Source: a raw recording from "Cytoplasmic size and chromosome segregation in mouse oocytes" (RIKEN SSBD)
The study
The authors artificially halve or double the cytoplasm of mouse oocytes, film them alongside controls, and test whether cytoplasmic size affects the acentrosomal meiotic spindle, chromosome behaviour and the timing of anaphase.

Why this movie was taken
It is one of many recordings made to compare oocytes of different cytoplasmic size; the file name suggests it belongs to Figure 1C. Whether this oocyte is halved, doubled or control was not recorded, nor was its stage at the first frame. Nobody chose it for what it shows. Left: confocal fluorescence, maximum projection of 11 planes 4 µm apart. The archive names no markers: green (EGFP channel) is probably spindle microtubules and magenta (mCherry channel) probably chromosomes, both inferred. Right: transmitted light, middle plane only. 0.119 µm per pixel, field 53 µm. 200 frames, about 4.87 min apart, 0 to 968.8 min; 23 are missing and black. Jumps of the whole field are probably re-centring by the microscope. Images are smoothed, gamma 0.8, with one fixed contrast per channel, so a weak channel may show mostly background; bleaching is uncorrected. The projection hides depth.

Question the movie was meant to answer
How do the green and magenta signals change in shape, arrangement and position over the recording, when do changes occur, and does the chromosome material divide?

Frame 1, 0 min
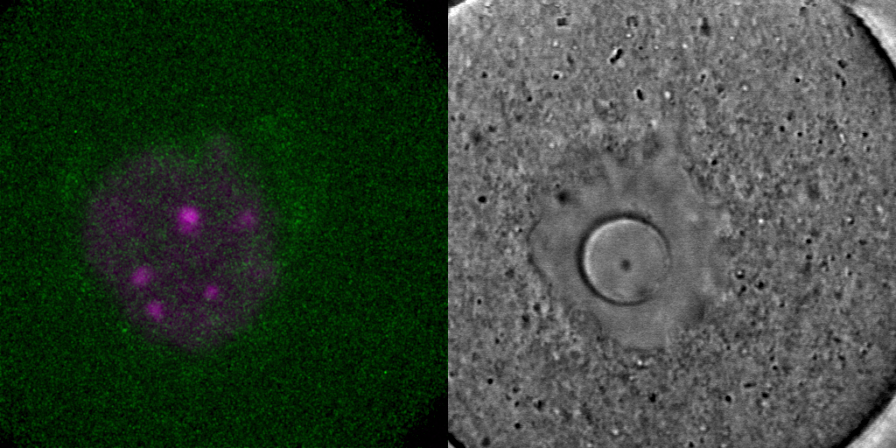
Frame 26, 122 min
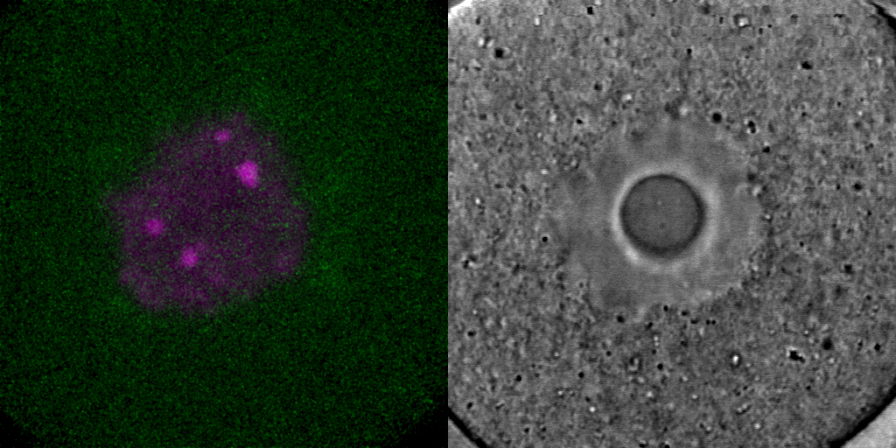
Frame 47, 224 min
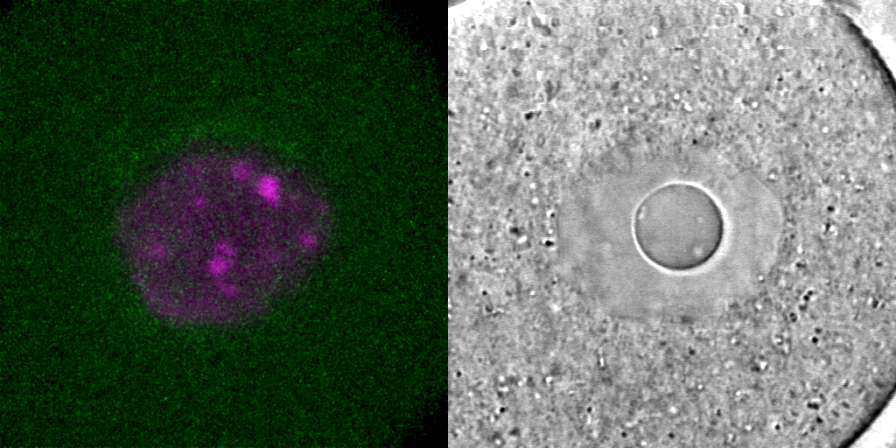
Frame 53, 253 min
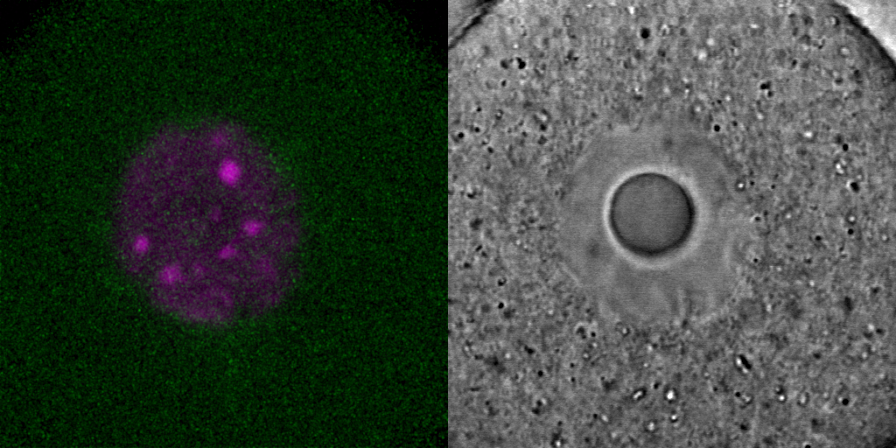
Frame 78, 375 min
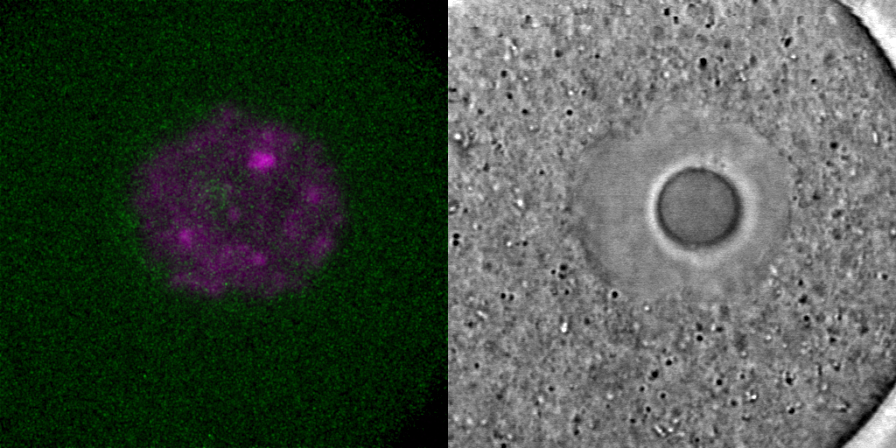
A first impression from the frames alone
The brightest chromatin focus stays docked at the nucleolar surface, on the same side, for about 6.4 h while the envelope deforms around it. Seen: in every contact-sheet frame from 0 to 385 min where both can be judged, the brightest probable-chromatin focus lies about 5-6.5 µm from the nucleolar centre, roughly the edge of this ~10 µm nucleolus. Its bearing swings only within about a quarter turn and never travels round the nucleolus; smaller foci shift more. These are by-eye estimates that assume the two panels are registered and that the brightest focus is always the same one. Inference: the nucleus rocks rather than freely rotating, which weakens Note 1's 'nuclear rotation', and one chromocentre is mechanically tied to the nucleolus without a chromatin ring. Envelope agitation would then be largely uncoupled from the nuclear interior. Established: NSN nuclei have nucleolus-associated chromocentres, but how long one contact lasts in a shaking nucleus is not given in the background.

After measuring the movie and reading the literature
One chromatin clump stays beside the nucleolus
In the one mouse egg cell that could be tested, the brightest clump of chromatin lay at the edge of the nucleolus, on the same side, in nearly every picture taken over 6.7 hours while the nuclear outline kept changing; whether the two are physically joined could not be tested from these flattened images.

What is missing comes first. No test of contact in depth, of chromocentre identity or of a mechanical link can be run on a maximum projection with inferred markers, and the three other movies are at the wrong stage: all start with ringed nuclei and condense within the first frames. Everything below is one focus in one oocyte.

This oocyte spends its first 7.5 h in prophase with scattered chromatin foci and no bright ring round its nucleolus, as in NSN nuclei. The first reader saw the brightest focus staying at the nucleolar edge. The pixels bear that out over 6.7 h. In 69 of 75 frames the brightest focus, chosen without regard to position, lies on the same side, 6.11 ± 0.46 µm from the centre of a nucleolus of radius 5.05 µm. Its inner edge meets the nucleolar edge in projection, 0.03 ± 0.47 µm apart. The second-brightest focus, by the same rule, keeps a side in only 47 of 75 frames with a distance SD of 1.61 µm. Mixing the focus's positions even among four neighbouring frames doubles the scatter, and no shuffle matched the real value. The envelope along the same ray swings from 8.7 to 16.2 µm without detectable effect. The focus breaks up in frames 86-91, and the nucleolus is gone by frame 94.

Several results limit the reading. In six frames another focus is brighter; in two the focus lies inside the fitted edge; in 14 the gap exceeds 0.4 µm. Two weaker rim foci are nearly as steady. Simulated free foci at the observed step almost never stay so steady, but slow ones can: 27% by scatter, 2.7% by occupancy. A stiff, crowded interior thus remains possible, and projection could hide a gap in depth; frames 4.87 min apart could miss brief detachment. Averaging did not enter.

The wider interpretation is only partly supported. The other foci turn half as much per step as this one, correlate weakly with it (0.39) and are not aligned by its rotation, so whole-nucleus rocking is not shown; nor is uncoupling of the interior from the envelope.

Association of chromocentres with the nucleolus is established, and they have been tracked live for 5 h, with transient detachment in SN oocytes (PMC10716162); NSN spots were called almost static over 2 h (PMC4016838). What is left as new is one long association time in one NSN-type nucleus. The source abstract does not mention it; the paper could not be read.

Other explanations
1. Stiff or crowded interior, no specific tether: about 35% as mechanism. For: slow free walkers are not excluded; two weaker rim foci are nearly as steady; constellation overlap exceeds random rotation up to about 20 frames. Against: most other foci vary two to four times more in distance.
2. Projection coincidence, focus above or below the nucleolus without contact: about 10%. For: maximum projection of planes 4 µm apart, no depth. Against: a depth offset would have to stay compensated over 75 frames; free walkers at the observed step do not do this.
3. Identity swaps: about 5% as a full explanation. For: 6 of 75 frames. Against: 69 of 75 in one sector with no prior; second-brightest focus only 47 of 75.
4. Tether to the envelope instead: under 5%. Gap to the envelope 6.0 ± 1.5 µm along the ray.
5. Panel misregistration: under 3%. Median offset zero; magenta shell coincides with the transmitted-light nucleolus with foci masked.
6. Fixed to one material point of the nucleolus: cannot tell. A vacuole-like spot shifts about +60° in bearing in frames 1-9 while the focus goes 72° to 97° to 67°, but it is close to centre and may move inside the nucleolus.

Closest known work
Nearest: PMC10716162 (opened). Live tracking of major-satellite chromocentres in mouse GV oocytes, 5-min intervals for 5 h. Same: H2B-bright chromocentres, oscillating at the nucleolus, mean speed 0.003 µm/s in SN controls (our median step, 0.87 µm per 4.87 min relative to the nucleolus, a check, is similar, though theirs is 3D and in another frame). Differs: nucleolar contact is described for SN oocytes, with transient detachment; NSN chromocentres are described as spread through the nucleoplasm. Left as new: how long one focus stays at the nucleolus in one NSN-type nucleus.
PMC4016838 (opened): NSN oocytes show 4/5 small heterochromatin spots around the nucleolus, 'almost static' over 0-120 min, moving outward at breakdown. Same: stable NSN spots by the nucleolus. Differs: shorter, no distance measured to the nucleolus in the passages read.
PMC9424315 (opened): cytoplasmic forces agitate the oocyte nucleus and enhance nucleolar mobility; no contact times in the passages read.
PMC9527251 (opened): H2B-YFP time-lapse of NSN oocytes; no single-focus tracking in the passages read.
PMC10380668 (opened): review; chromocentres drawn to the nucleolar periphery in the NSN-SN transition.

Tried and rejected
- Hough circles with LoG-peak ranking: misplaced the nucleolus and switched foci in some frames; replaced after checking overlays.
- Nearest-neighbour tracking without brightness: SD 0.85 µm, jumps to neighbours.
- Rigid rocking by de-rotation: no gain over the lab frame; rejected.
- Intranucleolar spot as rotation landmark: too near the centre and gone by frame 10.
- Random-walk nulls: exclude a free focus at the observed step, do not exclude a slow one; a free surface slider also fits poorly (7.5%).
- Repeat in other movies: wrong stage.

